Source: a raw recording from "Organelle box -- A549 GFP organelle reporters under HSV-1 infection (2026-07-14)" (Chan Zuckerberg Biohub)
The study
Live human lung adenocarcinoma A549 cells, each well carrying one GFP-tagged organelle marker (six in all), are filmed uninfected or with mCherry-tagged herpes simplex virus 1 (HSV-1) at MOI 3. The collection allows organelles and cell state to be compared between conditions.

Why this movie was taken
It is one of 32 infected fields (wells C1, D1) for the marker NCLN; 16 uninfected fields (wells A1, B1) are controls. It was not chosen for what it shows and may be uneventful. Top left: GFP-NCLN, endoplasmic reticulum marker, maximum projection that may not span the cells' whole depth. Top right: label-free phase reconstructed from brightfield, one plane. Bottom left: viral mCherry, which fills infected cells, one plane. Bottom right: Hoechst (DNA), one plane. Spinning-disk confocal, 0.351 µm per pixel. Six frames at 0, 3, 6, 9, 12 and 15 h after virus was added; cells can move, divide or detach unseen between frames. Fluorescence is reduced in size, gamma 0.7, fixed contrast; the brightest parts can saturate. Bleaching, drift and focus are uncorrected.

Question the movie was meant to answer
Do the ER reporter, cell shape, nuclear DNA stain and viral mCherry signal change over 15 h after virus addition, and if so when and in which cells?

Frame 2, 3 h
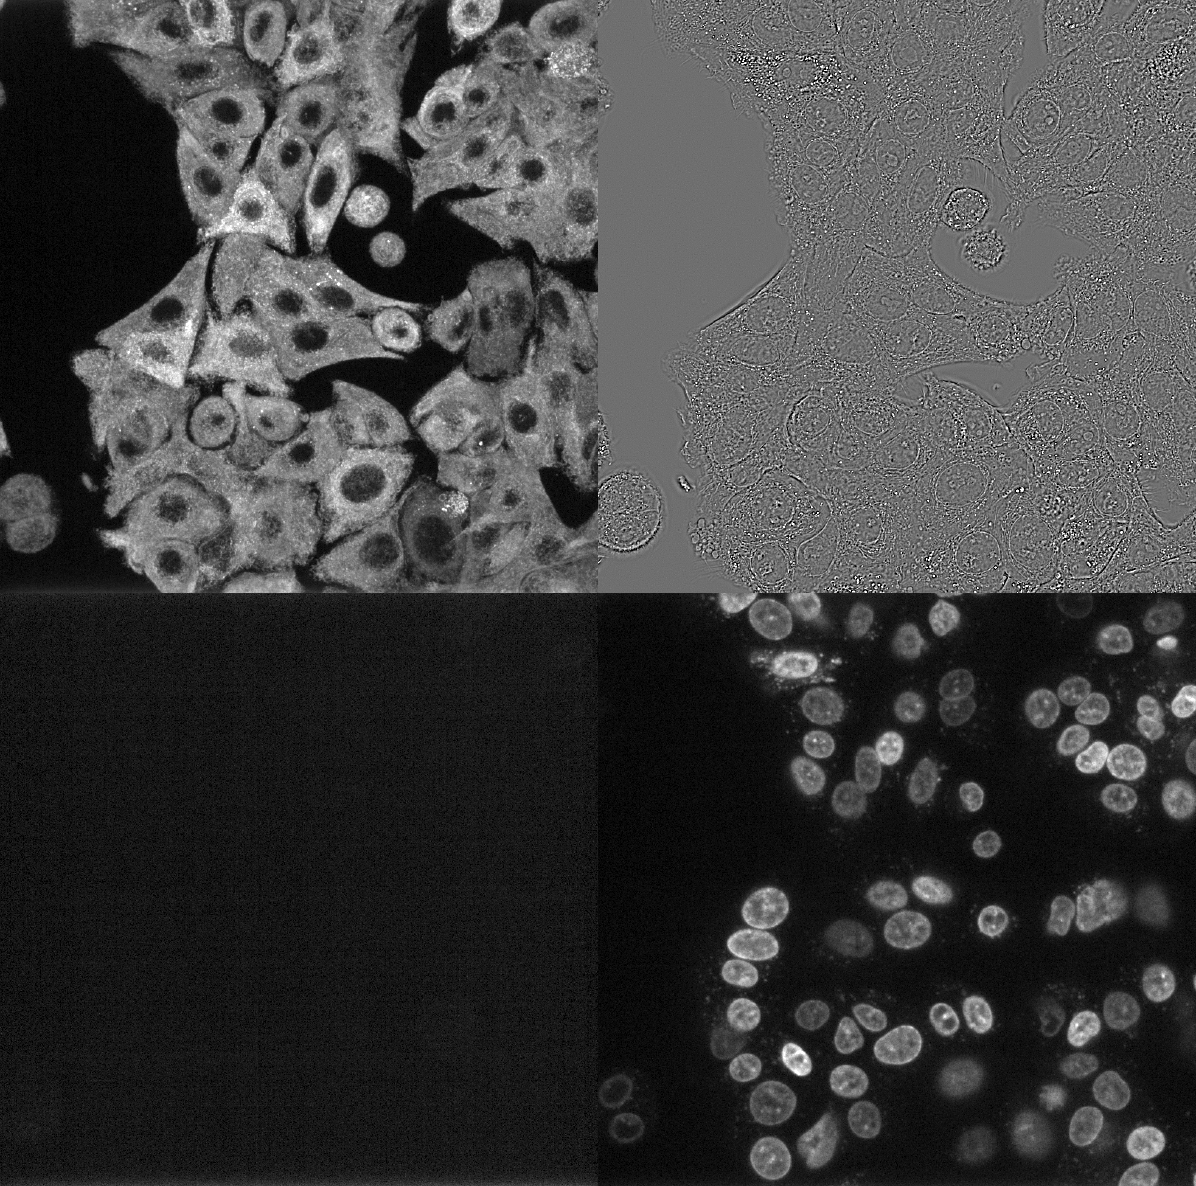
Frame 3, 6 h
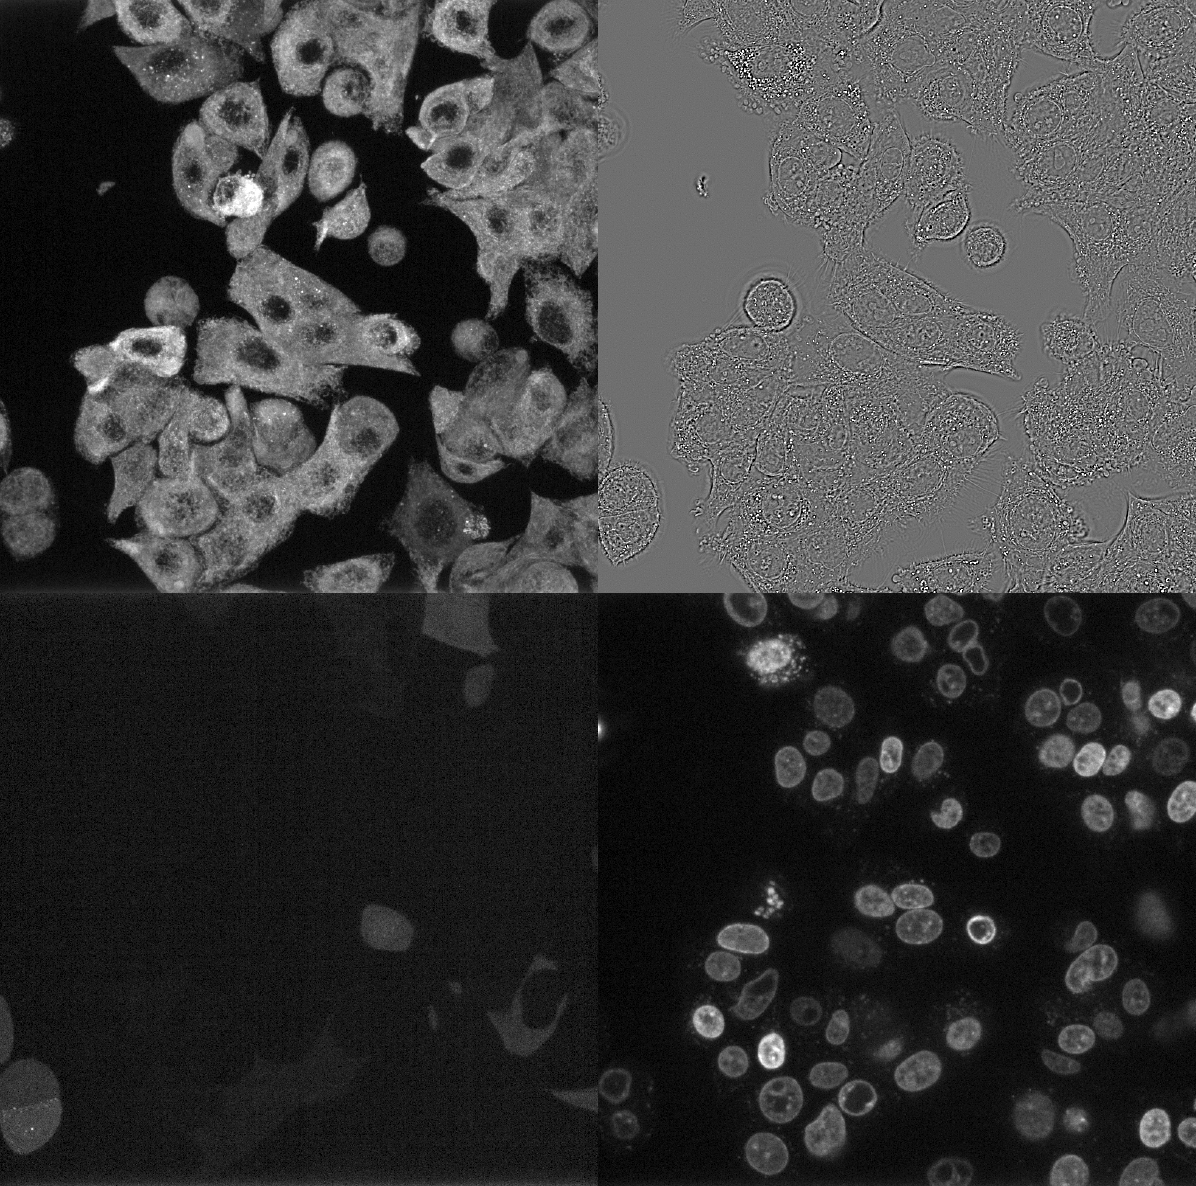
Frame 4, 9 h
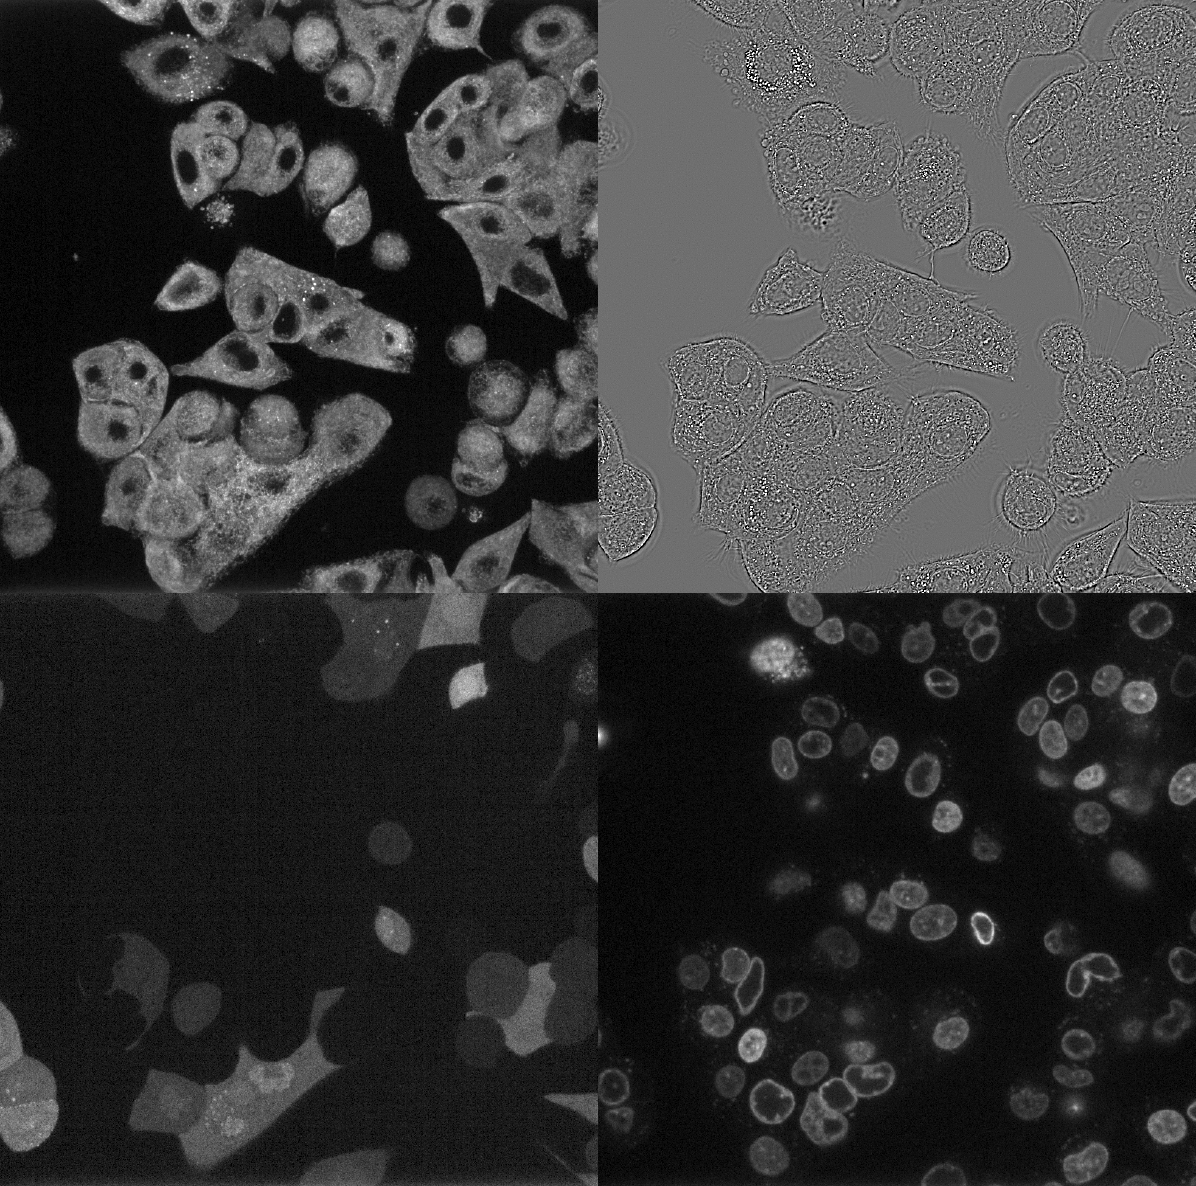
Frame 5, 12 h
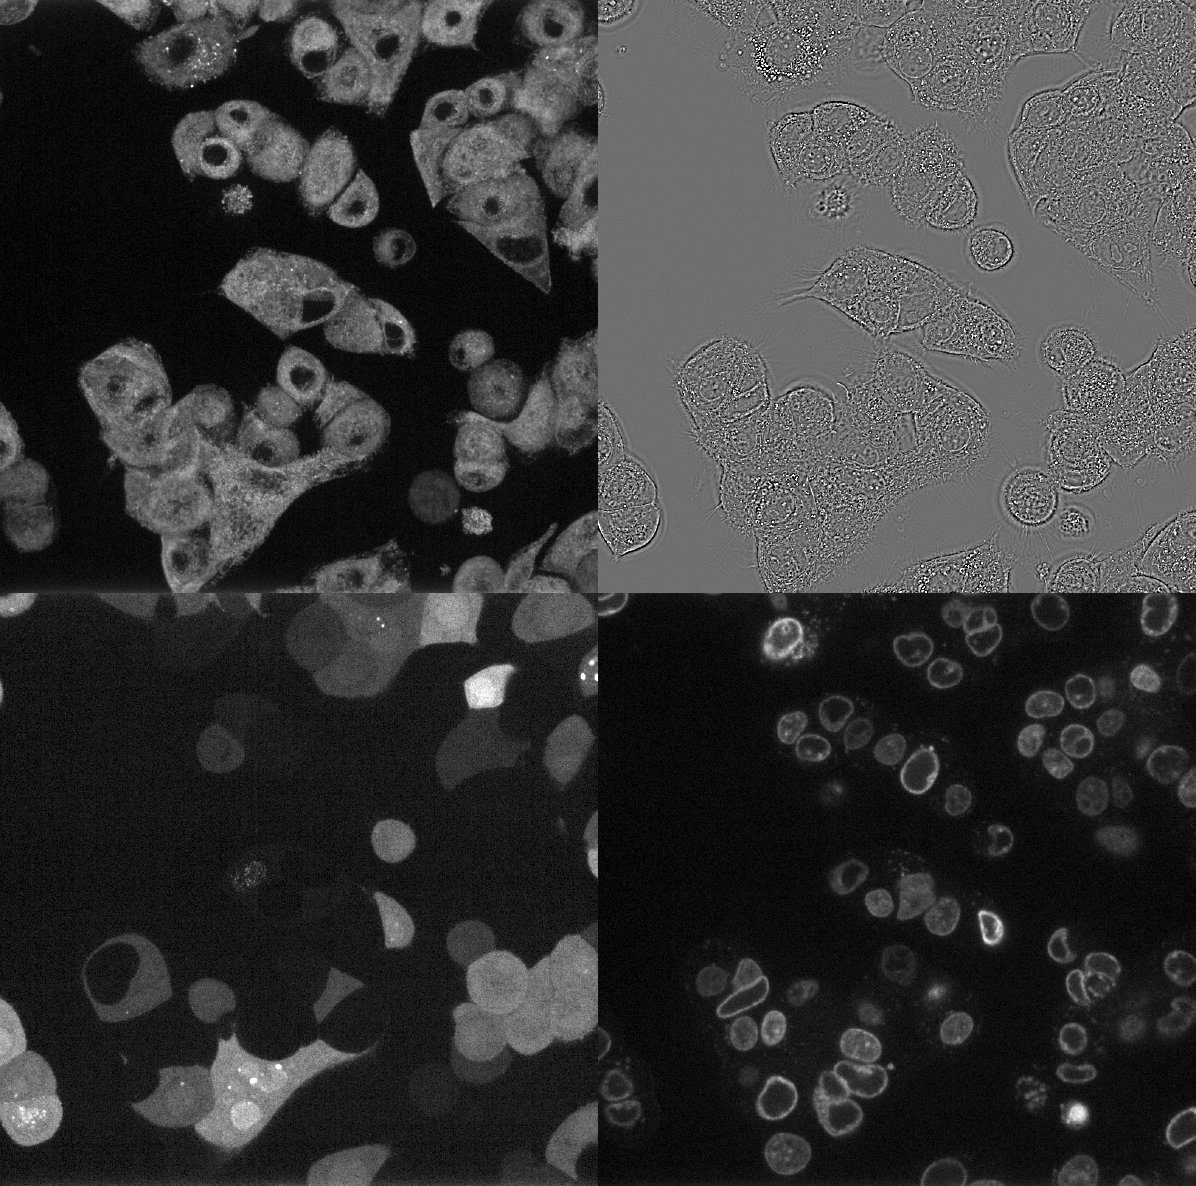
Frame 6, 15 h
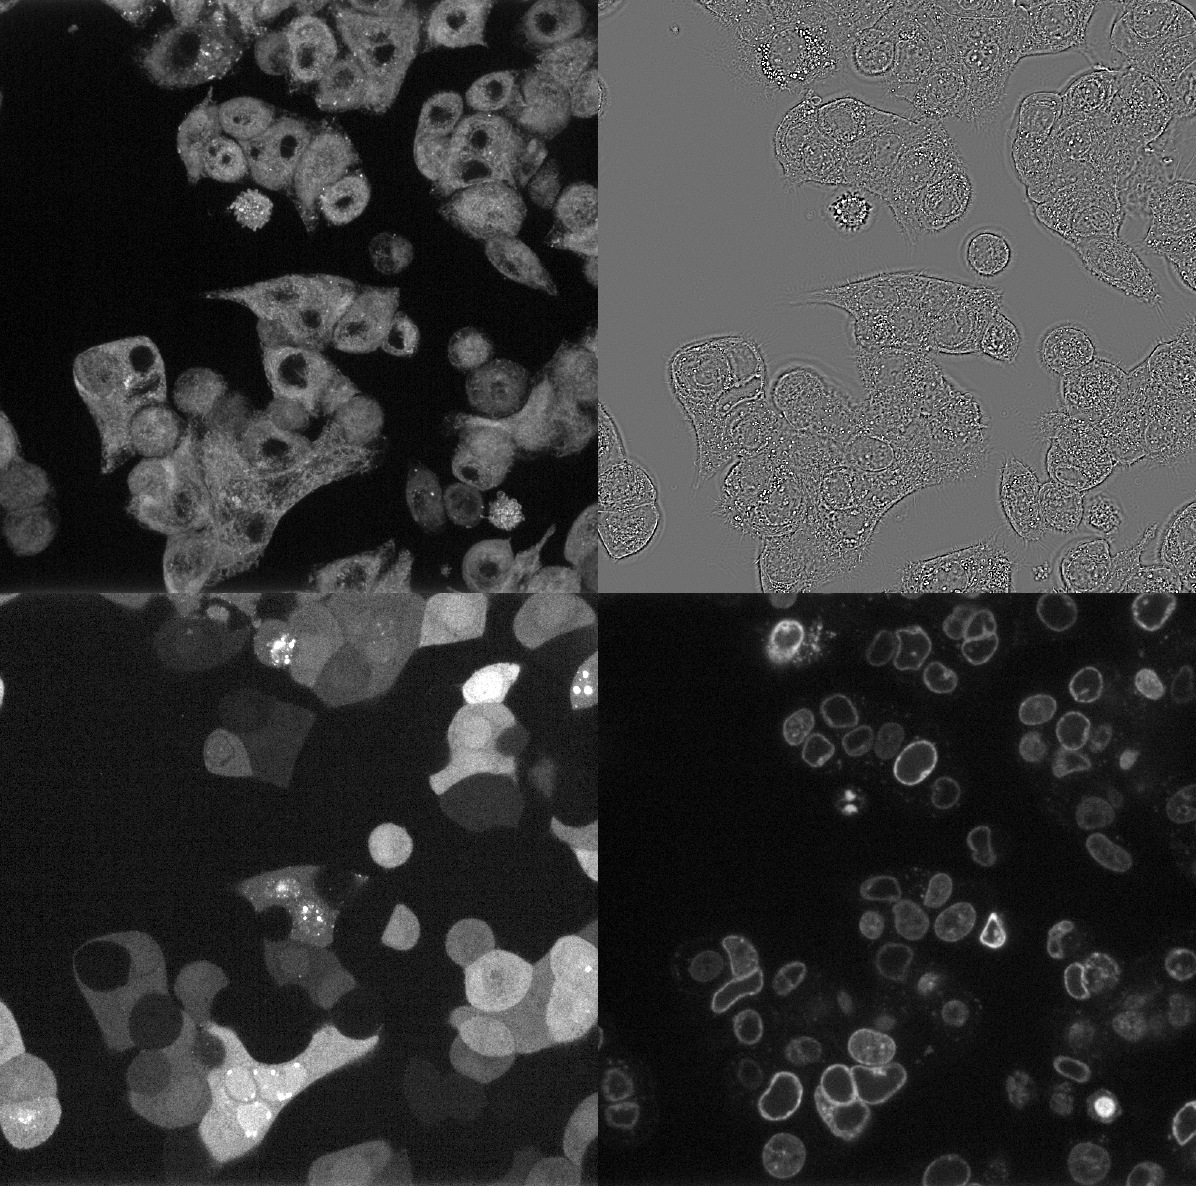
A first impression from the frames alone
Focal mCherry in weakly positive cells is visible by 9 h and in more than one cell. Seen: a weakly mCherry-positive cell at the upper field edge already contains small bright specks at 9 h, with specks still visible in that area at 12 h. The peninsula cell shows specks over a hollow nucleus at 12 h and whole-cell signal with coarse foci at 15 h. Many other cells brighten diffusely first. The notes dated the focal route to 12 h. Inference: there may be two routes of reporter appearance, focal and diffuse, caused by differing infection stage, gene dose or protein assembly. The tag is not stated, so the foci could be replication compartments, capsid assemblies or aggregates.

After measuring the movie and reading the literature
Viral red label occasionally starts as nuclear dots
In a minority of herpes-infected lung cells the virus's red label gathers into bright dots, mostly in the nucleus; usually the cell is already evenly red, and only very rarely (2 convincing cases among 92 counted nuclei) are the dots seen first.

See observation details.

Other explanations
Labelled replication compartments (0.25); mixed stock (0.1); cytoplasmic aggregates or debris (0.1); noise or display (0.01). A common sequence sampled every 3 h is compatible with all of these.

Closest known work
PMC3432071 (opened): VP26 fusions give grainy nuclei and aggregates in a subset of nuclei. PMC8123221 (opened at passages): live ICP4 compartments coalesce.

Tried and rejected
See full report.

